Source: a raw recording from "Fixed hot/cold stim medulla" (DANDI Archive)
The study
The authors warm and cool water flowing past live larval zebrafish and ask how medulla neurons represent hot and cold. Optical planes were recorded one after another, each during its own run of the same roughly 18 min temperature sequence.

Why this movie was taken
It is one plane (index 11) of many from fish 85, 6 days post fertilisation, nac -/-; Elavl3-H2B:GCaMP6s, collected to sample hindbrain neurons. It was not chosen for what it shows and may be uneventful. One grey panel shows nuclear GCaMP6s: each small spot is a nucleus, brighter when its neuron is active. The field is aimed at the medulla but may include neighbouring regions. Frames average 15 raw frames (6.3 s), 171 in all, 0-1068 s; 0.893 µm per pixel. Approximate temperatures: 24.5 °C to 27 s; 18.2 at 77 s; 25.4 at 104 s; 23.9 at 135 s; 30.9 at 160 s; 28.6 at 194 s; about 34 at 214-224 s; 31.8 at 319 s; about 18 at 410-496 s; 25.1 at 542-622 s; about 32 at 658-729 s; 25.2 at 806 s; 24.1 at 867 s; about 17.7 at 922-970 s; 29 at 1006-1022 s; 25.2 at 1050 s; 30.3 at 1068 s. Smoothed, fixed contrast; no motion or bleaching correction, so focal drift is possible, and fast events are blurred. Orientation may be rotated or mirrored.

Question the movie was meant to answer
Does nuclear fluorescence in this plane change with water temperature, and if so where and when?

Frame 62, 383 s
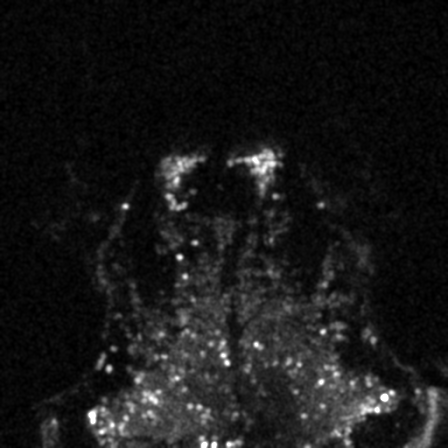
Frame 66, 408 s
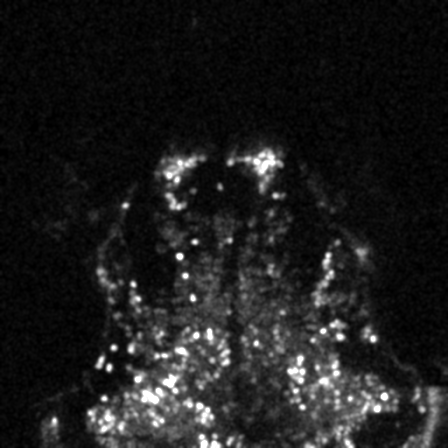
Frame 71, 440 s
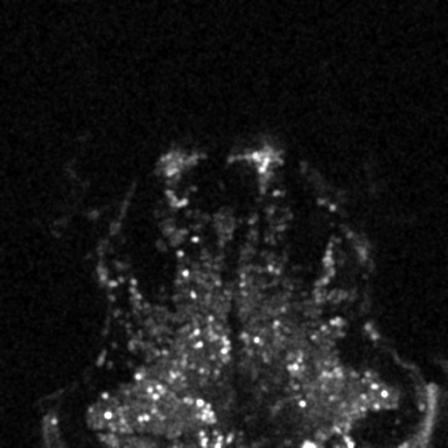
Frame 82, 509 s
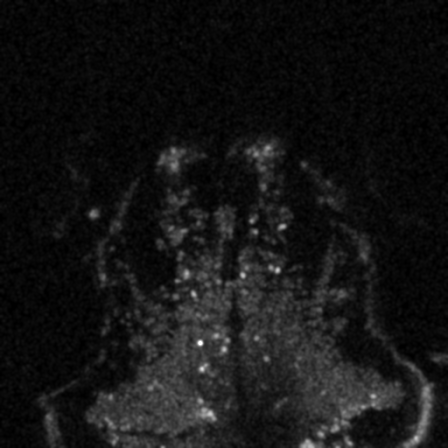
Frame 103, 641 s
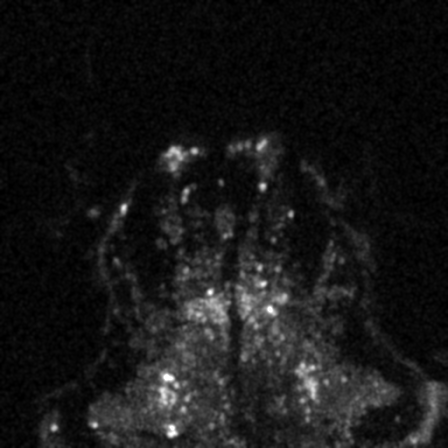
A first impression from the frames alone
Cold activity shifts along a row of four nuclei: the narrow-end cells adapt, the lobe-side cells persist. Seen: at 364-383 s the three nuclei nearer the narrow end brighten first, and the fourth, nearest the lobes, joins by 390-396 s. On the plateau the two narrow-end cells dim first (440-452 s), while the two lobe-side cells stay bright at 452-484 s. On the second long plateau all four are bright at 936-942 s, the narrow-end cell is dim by 955 s, and the lobe-side pair is still clear at 974 s. The notes list which cells fade but not that position in the row predicts it on both plateaus. Inference: serially arranged cells may form a phasic-to-tonic series, from differing adaptation or sequential connections. Against this, recruitment order is clear only on the slower second cooling, and a tilt of the tissue could move one end of the row out of focus.

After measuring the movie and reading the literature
One of four cold-activated cells clearly adapts
In one larval zebrafish, only one of four neighbouring cold-activated hindbrain cells lost more than half its signal on both long cold periods, and a test of 19 nearby cold cells found no sign that fading follows position.

The claim needs fading to follow position. I tested that and it came out against: among 19 cold-activated cells in the narrow region, position and persistence are unrelated on the first plateau (rho 0.00) and slightly opposed on the second (-0.18). A true depth correction cannot be made from one plane.

What is seen is narrower. When the water was cooled to about 18 °C, four nuclei in a row brightened. Late on the first long plateau the two nearer the narrow end kept 14% and 16% of their early signal, and the two nearer the lobes 71% and 92%. On the second plateau, at matched time, the four ratios were 0.74, 0.41, 0.78 and 0.78. The narrow-most cell no longer stands apart; it had simply started dimmer. One cell of four, the second, loses over half its signal at matched time on both plateaus.

Bright pixels were clipped, most in the second and fourth cells. In the less clipped rims the lobe-most cell fell to 0.51 on the second plateau, below the narrow-most cell's 0.68, which again opposes the ordered series. The first-plateau contrast survives in the rims.

Neighbours are mixed. Of eight cells at the narrow end, four lost half on the first plateau and four grew. On the lobe side two of eleven lost half. That excess, a roughly mirrored column, wider correlations in this plane, and the lobe-most cell being last or joint last on three of three coolings all lean toward the first reader. None is a clean test; the mirrored column was chosen afterwards.

Could the recording have made it? Partly. The image slid about three pixels as slow cooling ended, and dim-nucleus patterns changed within the first plateau (correlation 0.53) but not within the second (0.93). Focus may explain much of the narrow-most cell's loss. It is less likely to explain the second cell's, which recurs when focus measures are steadier. Averaging over 6.3 s makes small onset differences unreliable.

The row was found in none of five other movies. A phasic nucleus at the second cell's position appears in plane 13 of the same fish.

My reading is a local mixture of cold-response time courses, in one fish. Whether the fading is neural, what the cells are and how they connect are untested. The nearest paper I opened reports a hindbrain calcium surge during gradual cooling, without such classes in the passages read; the study's own paper was not found.

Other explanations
1. Focus or tilt alone, about 10% for the whole effect and about 45% as a main part of N1's first-plateau fall (inferred). For: image slide, pattern change, doubled reference contrast, and neighbours growing as N1 and N2 fade. Against: y-shift moves from -1.9 to -0.2 px at 408-427 s, mostly before N1 and N2 fall; N2 fades on the second plateau with steadier focus measures. Not settled: y-shift is only a proxy for depth.
2. Ordered phasic-to-tonic series, about 4%. For: first-plateau ratios and the post-hoc mirror column. Against: second-plateau ratios, rim ratio of N4 below N1, 4 of 8 narrow-end cells growing, no trend in 19 cells.
3. Serial connections, about 1%. No test possible here; recruitment gaps are 0 to about 3 frames.
4. Clipping makes N3 and N4 look persistent: partly true. It understates their early fading (N4 second-plateau disc 0.78, rim 0.51), but the first-plateau contrast survives in the rim (0.08, 0.12, 1.26, 0.86).
5. Bleaching, under 2%: all four recover on the third cooling.

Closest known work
Nearest opened: PMC8996001 (passages). Same: larval zebrafish, calcium imaging, gradual cooling raises calcium in the hindbrain. Differs: anaesthesia study; no adapting or persistent classes and no row of cells in the passages read. Left as new: only the time courses of these four nuclei in one fish, not a rule.
PMC13171105 (opened, passages): mouse cold-selective spinal projection neurons. Same: central cold pathway. Differs: species, level, no spatial order in the passages.
PMC4843090 (abstract only): insect thermosensory review; general relative.
Established knowledge, a lead and not a test: phasic and tonic thermal responses are a classical distinction, and adapting and non-adapting temperature cells have been described in larval zebrafish hindbrain; that paper was not found or opened.

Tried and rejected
Local position test on 19 cells, and by side: left (n=11) rho 0.12 (p 0.35) and -0.10 (p 0.62); right (n=8) -0.02 and -0.24. Wider population in this plane: rho 0.06-0.08 on the first plateau, 0.20-0.22 (p 0.004-0.008) on the second, which runs in the claimed direction but across the whole field; cells at y<330 (n=61) gave rho 0.29 and 0.26 for fading and 0.47 for later onset toward the lobes, also in the claimed direction, but this set includes the anterior clusters and does not hold in the narrow region. Peak-tracked and fixed-disc traces agree. Ring-shaped dim nucleus as focus marker: only about 25% change, noisy. N1/N2 response during cooling to 25 °C: mean 0.04 above baseline, too unclear to use. The lobe-side focus reference has only 3 nuclei, all lateral to the row. My earlier statement that saturation was minor was wrong and is replaced by a check.

